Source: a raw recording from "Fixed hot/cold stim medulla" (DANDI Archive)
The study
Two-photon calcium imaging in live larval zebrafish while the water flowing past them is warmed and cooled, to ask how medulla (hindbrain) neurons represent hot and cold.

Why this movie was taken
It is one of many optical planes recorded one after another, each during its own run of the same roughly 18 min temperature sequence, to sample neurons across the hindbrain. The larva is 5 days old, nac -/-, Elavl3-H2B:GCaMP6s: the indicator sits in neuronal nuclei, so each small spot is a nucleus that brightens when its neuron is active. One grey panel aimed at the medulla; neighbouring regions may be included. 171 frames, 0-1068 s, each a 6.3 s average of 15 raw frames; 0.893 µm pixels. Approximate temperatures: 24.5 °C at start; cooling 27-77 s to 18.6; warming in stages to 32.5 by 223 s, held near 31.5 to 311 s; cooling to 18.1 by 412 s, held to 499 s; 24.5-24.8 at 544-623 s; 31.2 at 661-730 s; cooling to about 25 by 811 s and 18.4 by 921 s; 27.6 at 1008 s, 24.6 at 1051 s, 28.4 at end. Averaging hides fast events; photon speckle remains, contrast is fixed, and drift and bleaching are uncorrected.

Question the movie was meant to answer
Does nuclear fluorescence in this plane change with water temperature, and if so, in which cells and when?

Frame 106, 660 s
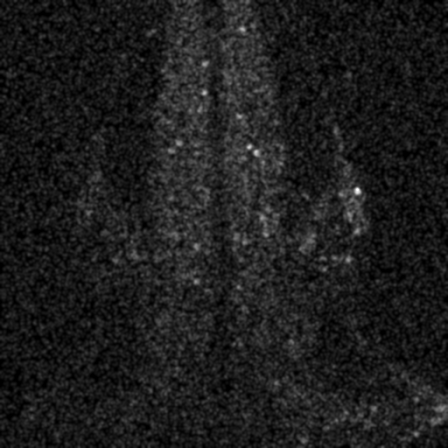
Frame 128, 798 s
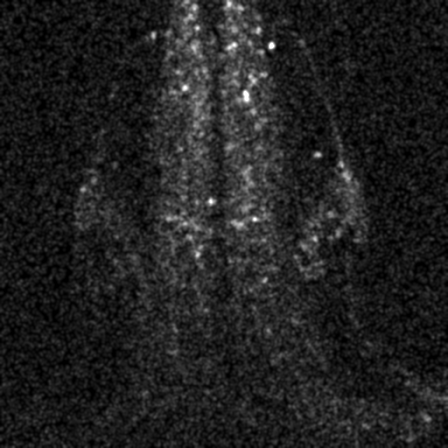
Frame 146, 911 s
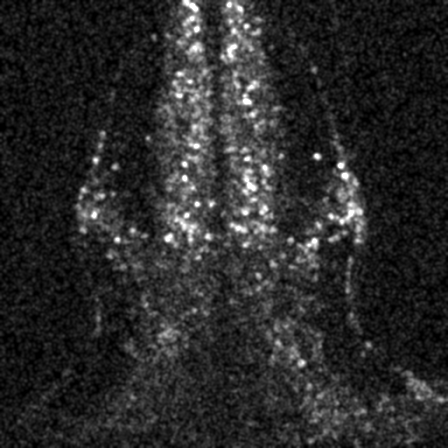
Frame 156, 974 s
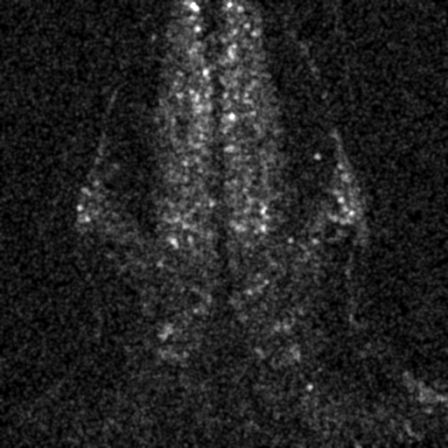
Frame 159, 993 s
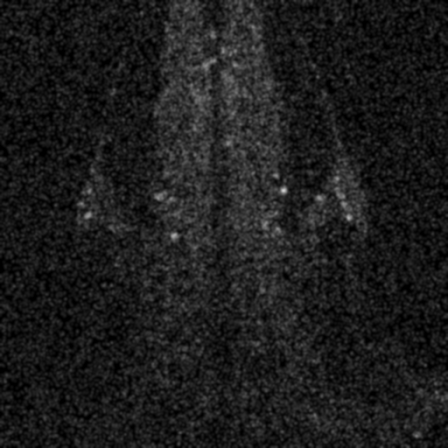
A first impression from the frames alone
Activity goes on, off and on again during one descent in temperature, so absolute temperature alone cannot explain it. Seen: nuclei are active at 792-798 s (about 26-27 °C), nearly silent at 854 s when the water has only drifted to about 24 °C, active again from 880 s (about 23 °C) and widespread by 911 s. Inference: a cell reading absolute temperature should not fall silent at a value between two values that excite it. The pause acts as a natural experiment favouring falling-temperature drive or fast adaptation to a running baseline. Swimming bouts at each cooling onset could give the same pattern. The silence is shared by many nuclei and recognisable cells fade in place, which favours activity over depth drift.

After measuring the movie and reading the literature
Cooling cells go quiet midway through cooling
In a larval zebrafish hindbrain, 42 of 598 measured nuclei lit up as warm water cooled, went quiet when cooling nearly stopped near 24 °C and lit up again in colder water, so they respond to recent temperature history and not only to the present temperature; how they do this is untested.

In this hindbrain plane, 42 of 598 measured nuclei brighten as water cools from a warm hold through about 27 °C, go quiet when cooling nearly stops near 24.4 °C, and return when it resumes. Choosing nuclei by the third cooling favours such a pattern, so I also chose them by the second alone: 34 of 46 were then on-off-on in the third, against 7.4 expected. The pattern is clear in three further planes of the same fish, weaker in fish 73, and absent as a group effect in fish 94.

Two tests needed to name a cause could not be run: tail movement and depth were not recorded. The brain shifts with temperature (r=0.87), but at matched positions the nuclei are silent (0.005 against 0.22), and the image at the pause resembles the neutral one. Averaging 6.3 s could hide swimming but could not create a dip lasting over 30 s. Light from neighbours could imitate a mixture of signals.

What is seen is that present temperature alone does not set the response. On the second cooling, 41 of 42 nuclei are brighter than on warming through the same temperatures, 33 at z>2, though from only two cooling and four warming frames. The pause by itself does not prove this, since a cell excited above and below home temperature would also pause. Nor does falling rate suffice: a late cooling after cold and brief warmth leaves 41 of 42 below half of their earlier response. Recent history matters.

Why is not settled. The nuclei have dropped to 57% of peak by 810 s, about when the pause begins, and other nuclei carry only the first phase (7) or only the cold phase (102). Adding those two groups predicts the unselected half of the recording better than one adapting signal plus cold in 36 of 42 nuclei (0.84 against 0.61 for the mean). Against this, the adapting model wins for the mean in two other planes, templates from other planes fit less well, and the first signal fails to end during continued cooling in the main plane (3 of 7 nuclei) and in fish 73 (0 of 22), while doing so in most such nuclei of four movies. I put two added signals at 45% and one adapting signal at 38%.

Level and change channels are known in flies (PMC10624821). What may be new is dependence on recent warmth in fish hindbrain nuclei. The dataset's own paper was not found. The decisive test is to stop cooling at 28, 26, 24 and 22 °C after short and long warm holds, with the tail tracked or paralysed.

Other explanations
1. One signal adapting to a running baseline (30-90 s), with or without a cold term, the first reader's reading: about 38%. For: wins in planes 5 and 7; explains the silent late cooling. Against: trained on 0-630 s it predicts 0.16 at 795 s where 0.55 is seen (main); loses in 36 of 42 main nuclei; dimming precedes the pause.
2. Pure rate of fall: about 2%, by the late cooling. Rate plus cold does fairly well in main (held-out 0.51 and 0.71 v 0.65 and 0.61 for adapting plus cold), so rate as one component is open.
3. Fixed temperature code, including a U-shape around home temperature: under 2%. The U-shape would also pause, which the first reader missed; direction excludes it.
4. Swimming or arousal at cooling: about 8%. Not testable, no tail record; jitter does not rise in main, though it does in plane 5 (0.25 v 0.14 neutral) and fish 73 (0.15 v 0.09).
5. Depth drift: about 5%. For: y drift tracks temperature. Against: matched-position silence, image correlations, repeats across planes of fish 92.
6. Processing: projection does not apply (one plane). Averaging 6.3 s hides bouts and blurs onsets but cannot make a dip lasting over 30 s. The clip is nearly the whole recording. Smoothing and out-of-plane light can mix neighbours and imitate a sum; 32 of 42 have no segmented neighbour within 7 px.

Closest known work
Nearest opened: PMC10624821 (passages read), Drosophila thermosensory projection neurons. Same: 'thermometer' neurons beside transient rate-driven ones, and downstream cells with an ON transient plus higher steady firing in the cold. Differs: fly, fast changes, ON responses to either direction and independent of absolute temperature. Left as new: in larval zebrafish hindbrain nuclei, a response to cooling that depends on minutes of warm history, and its silence at an interrupted ramp.
PMC4843090 (passages read), insect review: ON and OFF thermal channels formed by integrating two receptor types; no vertebrate or interrupted ramp in the passages seen.
PMC10641456 (passages read), Drosophila larval cool cells, primary sensory neurons; no two-phase pause test in the passages seen.
PMC9831669 (passages read), mouse spinal cold circuit; no test of level against change in the passages seen.
PMC13742151 (not opened), mouse parabrachial cold-responsive neurons, abstract only.
Leads recalled, not tested: zebrafish heat models of level plus change (Haesemeyer), mouse spinal neurons reporting cooling change (Ran and colleagues).

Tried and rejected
Whole-field mean cannot separate cell groups. Traces without surround subtraction gave 70 on-off-on nuclei, and 313 in plane 12, inflated by background and a brightness step; replaced by a check. Single models: none wins everywhere; some held-out scores are strongly negative. For the small H1-only groups the cooling models fit poorly and a static curve fits better in full fits. Cross-plane templates are weaker than same-plane ones. 'The pause is not needed' was a claim of my first draft; per-nucleus counts do not support it in the main plane or fish 73. 'Repeats in 5 of 5' was also narrowed after a check. Temperatures are straight lines between stated breakpoints, not the log. Tail movement and depth were not testable.

